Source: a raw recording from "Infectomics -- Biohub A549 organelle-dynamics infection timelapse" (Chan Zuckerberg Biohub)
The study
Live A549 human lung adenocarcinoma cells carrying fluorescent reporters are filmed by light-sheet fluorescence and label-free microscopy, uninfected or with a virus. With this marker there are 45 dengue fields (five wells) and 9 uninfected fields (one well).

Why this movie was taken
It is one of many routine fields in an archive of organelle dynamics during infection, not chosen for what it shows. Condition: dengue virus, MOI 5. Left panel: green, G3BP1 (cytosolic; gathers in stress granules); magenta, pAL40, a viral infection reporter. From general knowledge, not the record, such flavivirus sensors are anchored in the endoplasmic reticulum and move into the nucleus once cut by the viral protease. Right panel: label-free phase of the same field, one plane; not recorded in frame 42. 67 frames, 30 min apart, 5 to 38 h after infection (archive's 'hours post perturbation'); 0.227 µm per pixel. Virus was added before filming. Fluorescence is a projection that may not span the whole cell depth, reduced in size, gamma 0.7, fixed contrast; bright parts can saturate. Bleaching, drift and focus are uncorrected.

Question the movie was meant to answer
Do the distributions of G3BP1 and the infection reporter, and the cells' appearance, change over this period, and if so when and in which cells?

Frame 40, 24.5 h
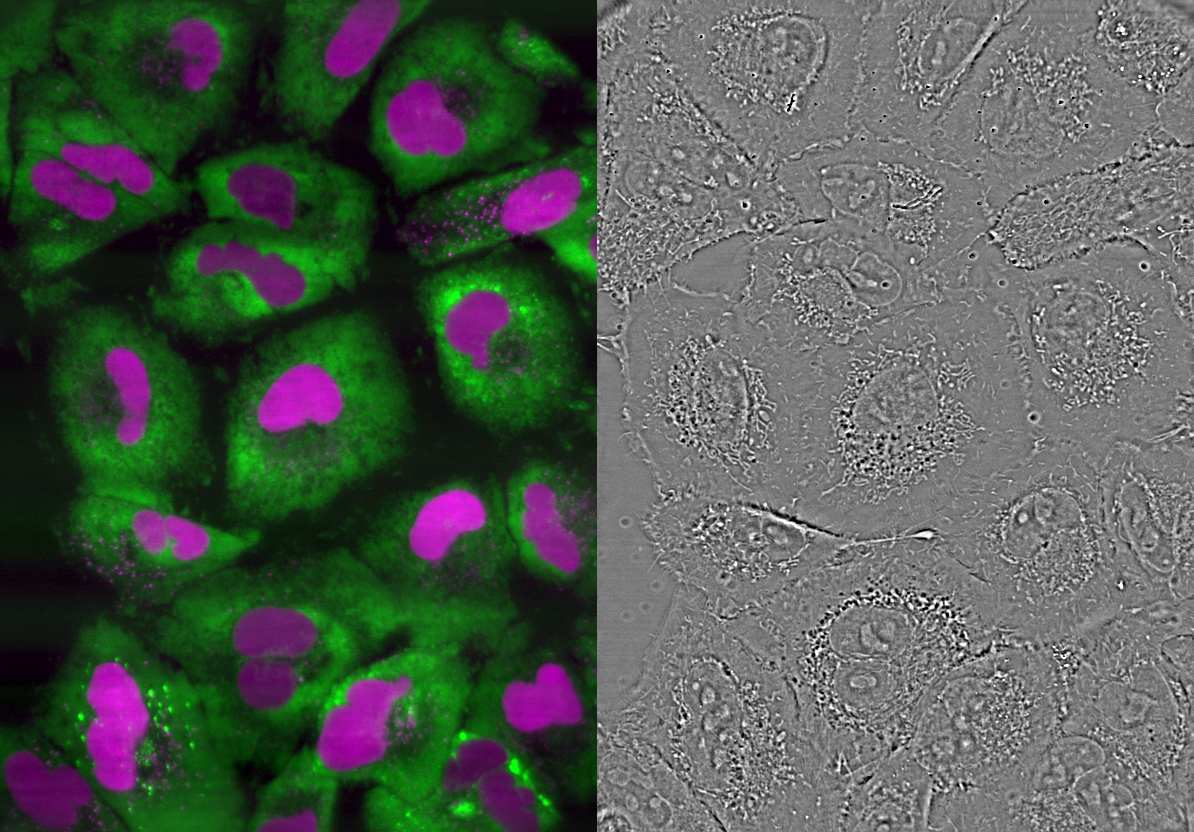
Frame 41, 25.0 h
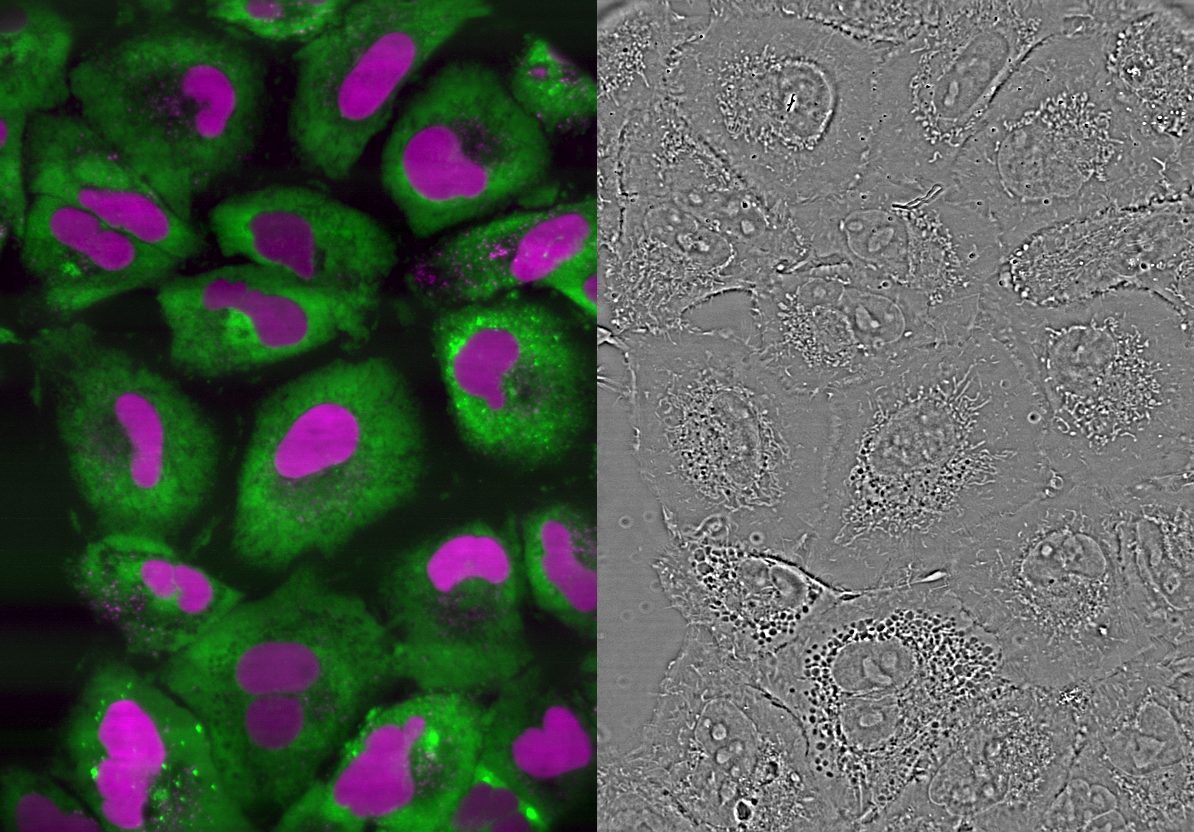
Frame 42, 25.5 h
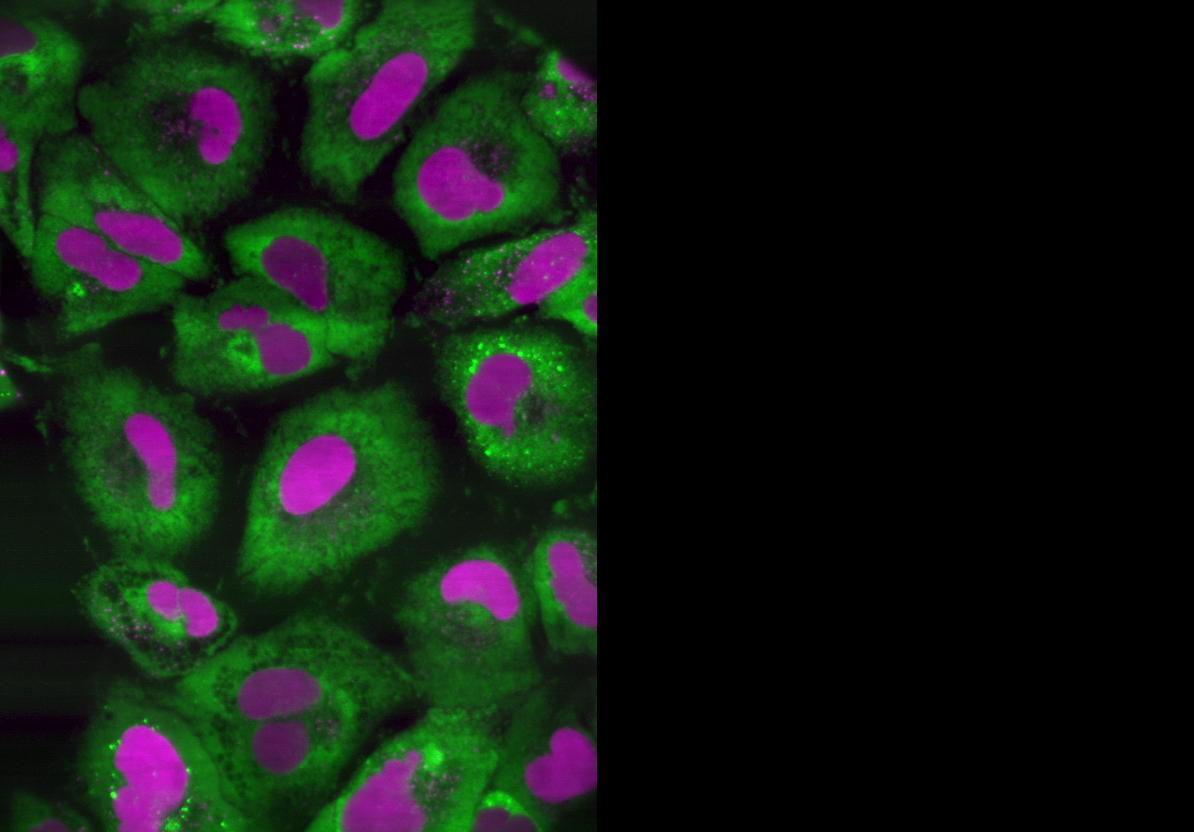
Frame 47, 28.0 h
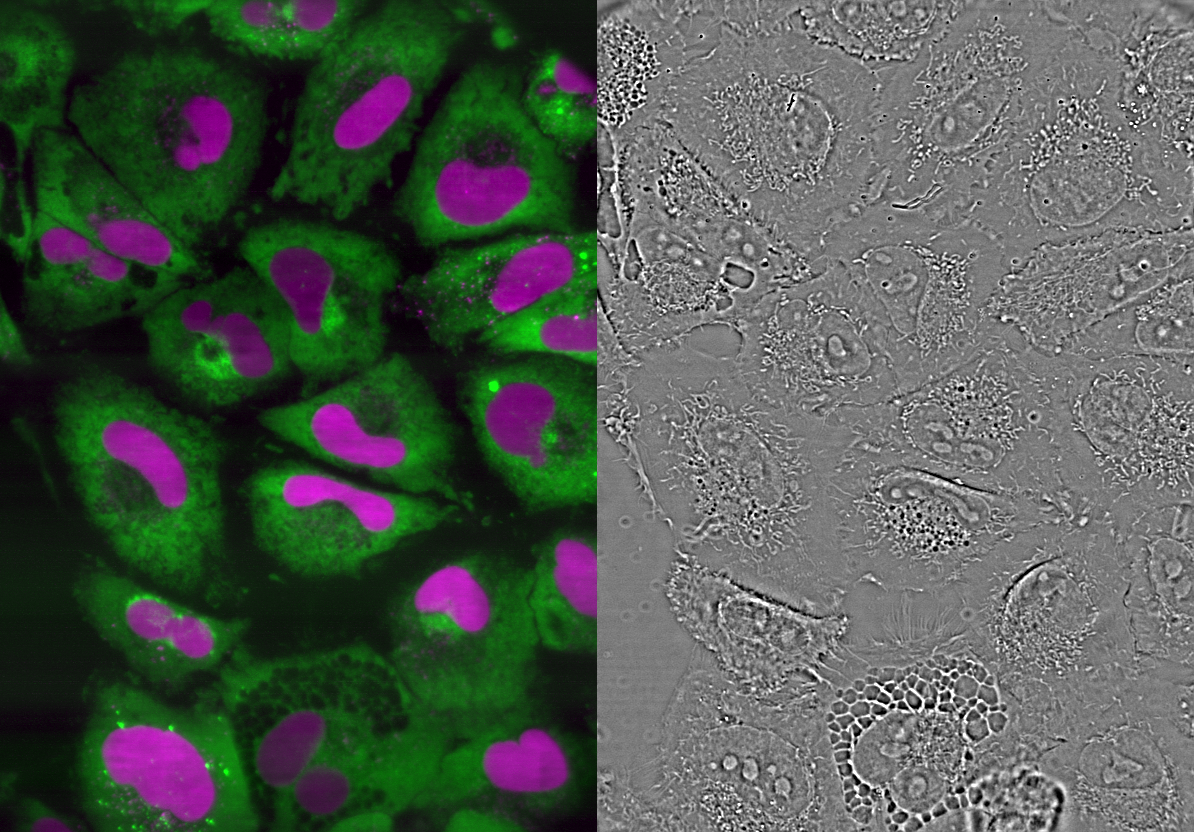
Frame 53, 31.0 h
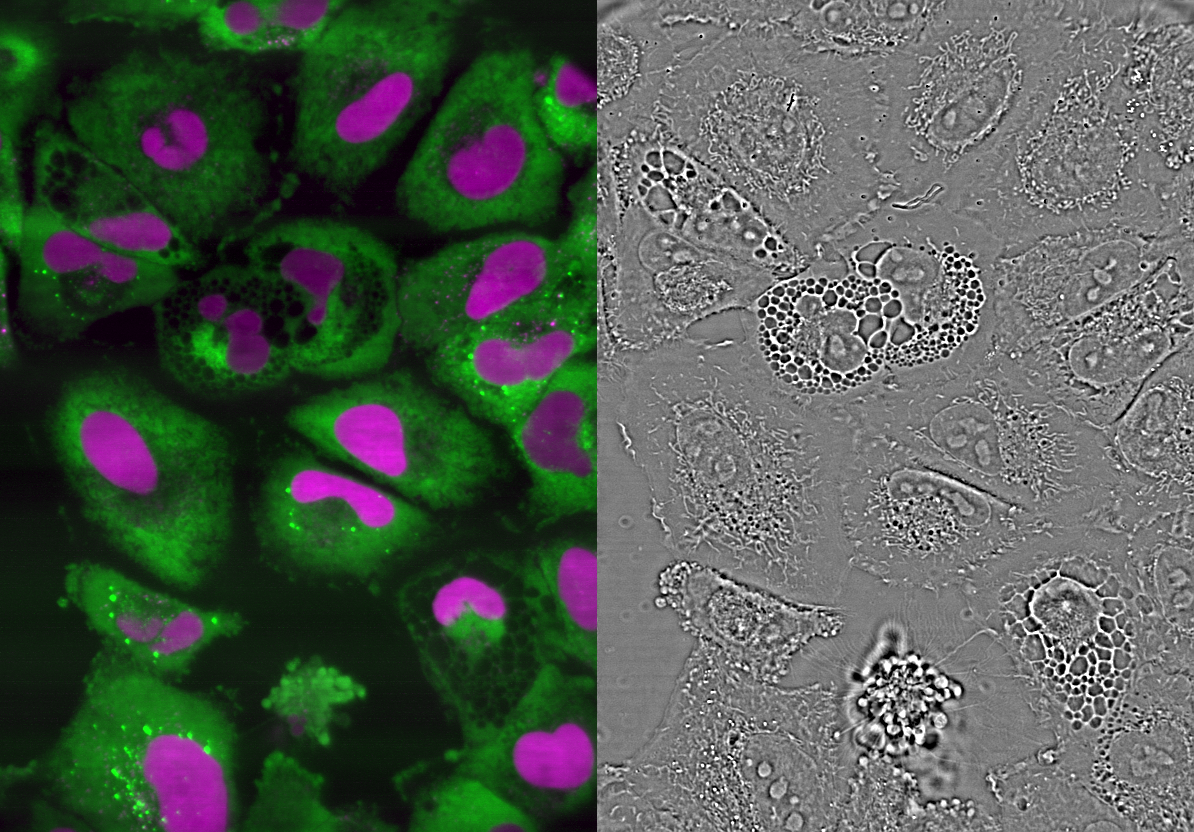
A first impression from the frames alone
Massive vacuolation fills infected cells and then clears in several of them within hours. Seen: dark-rimmed bodies ring the nuclei at 24.5 h and swell into tightly packed, G3BP1-excluding compartments. The small puncta-rich cell clears by about 28 h. The lower-right cell, packed at 30-31 h, is flat with ordinary organelles by 33 h. The upper-left cell also clears, while the binucleate cell dies still vacuolated. Known: ER-derived vacuoles in Zika infection are linked to a paraptosis-like death. Inference: here the swelling is a recoverable state, so a large volume of fluid or membrane is removed in about 1-2 h, by resorption, fusion with the surface, or ion-driven shrinkage. Vacuole identity is unknown.

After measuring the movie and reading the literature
Dengue-exposed cells fill with vacuoles, then often clear
In cultures exposed to dengue virus, some cells fill with large bubbles about one day after infection; 7 of 10 strongly affected cells that I followed lost all or most of them within about 2 to 5 hours, but 3 of those 7 died later, so clearing did not always mean recovery.

Some dengue-exposed A549 cells fill with large vacuoles about a day after infection, and most of the ones I followed then lose them. What this means for the cell is mixed. Of 10 strongly vacuolated cells in three wells, chosen by eye, 5 cleared fully, 2 mostly, 2 died vacuolated and 1 was still vacuolated at the end. Three of the 7 that cleared died later: the small B3 cell about 10 h afterwards and both A2 cells within about 1.5-3.5 h. So the swelling is reversible, but 'recoverable cell state' is supported for only 4 of 10 cells, and only for the 5-10 h that remained.

The test that would decide the mechanism, a compartment marker with fast three-dimensional imaging, cannot be run here.

The vacuoles are round, phase-dark with bright rims, and exclude G3BP1, against lipid droplets. The field count in B3 is near zero until 24 h, 159 at 30.5 h and 3 at 37 h. Onsets differ by hours within one field. In the lower-right cell many small vacuoles give way to a few giant ones, a last crescent at 32.5 h, and none at 33 h; this sequence was seen in one cell. Whole episodes last about 2-5 h, longer than the 1-2 h first proposed.

Could the data handling produce it? The phase is one plane and the fluorescence a projection that may not span the cell. Vacuole loss in both together in four cells, with steady focus, makes a plane shift unlikely. Small residual vacuoles could be hidden, so 'fully cleared' means cleared of visible ones. Thirty-minute sampling cannot tell fusion with the surface from resorption.

Massive vacuolation recurs in A2 and B1, with a milder case in A3. I found none in two uninfected fields; the largest detector hits there are surface blebs. Both controls come from well A1, and one vacuolated A2 cell shows no reporter signal, so a link with dengue is likely, not proved.

Reversible swelling of endolysosomes is the favoured but inferred identity, from drug-swollen lysosomes that fuse and recover within 8 h. Dilated ER, the account cited for Zika, is a close rival, and the deaths after clearing keep a paraptosis-like course open. The nearest viral precedent I opened is BK polyomavirus, whose transient vacuoles vanish apparently without harm. I found no report of clearing in flavivirus infection, but the central Zika paper could not be opened. What remains new is the cell-by-cell clearing and its mixed outcome in dengue-exposed cells: a new case of a known kind.

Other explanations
(a) ER-derived, paraptosis-like vacuolation as in Zika, with a temporary lull before death. For: 5 of 10 cells dead by the end, 2 while vacuolated, 3 after clearing. Against: 4 cells cleared all or most vacuoles and were alive 5-10 h later; follow-up then ends. 0.4 (overlaps ER identity).
(b) Uptake of material from dying neighbours, as in late-wave BK polyomavirus vacuolation. For: late onset and adjacent affected cells. Against: two B3 cells vacuolate at f40-41, before the adjacent death at f44. No spatial statistics run. 0.2, not exclusive.
(c) Medium, temperature or light stress, or a well effect. Against: hours between onsets in one field and unaffected neighbours; controls are one well only. 0.15.
(d) Plane or projection artefact producing the clearing. Against: phase plane and projected G3BP1 agree in cells 3, 4, 7, 8. 0.05.
(e) Lipid droplets: phase-dark interior and coalescence to about 20 µm2 argue against. 0.03.
(f) Surface blebs: account for the three largest control hits and some late hits, not for internal holes.

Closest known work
Nearest opened: PMC11581322 (passages). BK polyomavirus causes transient endolysosomal vacuoles in a fraction of renal cells that vanish apparently without harm, with a late wave around lysed cells. Same: virus-associated, transient, in some cells. Differs: DNA virus, early entry-driven wave, other cell type. 
PMC10803372 (opened, passages): drug-induced late endosome/lysosome vacuoles fuse and resolve, most cells normal within 8 h of washout. Same morphology and reversal; no virus.
PMC9555206 and PMC7508361 (opened, passages): Zika vacuolation described as paraptosis-like; no clearing in the passages read.
PMC8121593 (opened, passages): dengue exposure vacuolates blood monocytes; no clearing in the passages read.
PMC5470047 (Monel 2017, Zika massive vacuolation; NOT opened): the key paper, known only through others.
Left as new: per-cell follow-up showing clearing, with mixed fate, in dengue-exposed A549 cells.

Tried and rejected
My first submission said cleared cells mostly recover and listed both A2 cells as survivors; following them to the end showed both die, so this is withdrawn.
A closing-based G3BP1 hole map gave as much signal in controls as in dengue, in fact more: not specific. A closed-rim phase detector missed visible vacuoles. Strict blob thresholds also missed them; the setting used gave 0 in two vacuole-free frames and 55-159 in visible cases, and was chosen on those frames, two of them from the main field.
Against or weak: controls have detector hits in scattered frames (up to 27); only the three largest were inspected, all surface blebs. Hole area in the small and binucleate boxes does not track vacuoles cleanly. The giant-vacuole measurement in cell 3 is rough (17 µm2 already at f51, false hit at f48). In the A3 cell the phase bodies are obvious but G3BP1 holes are faint, so G3BP1 is not always an independent check. G3BP1 puncta against vacuoles: rise in cell 7 and the pair, none in cell 3; no claim. No comparison of death rates between vacuolated and non-vacuolated cells was made.

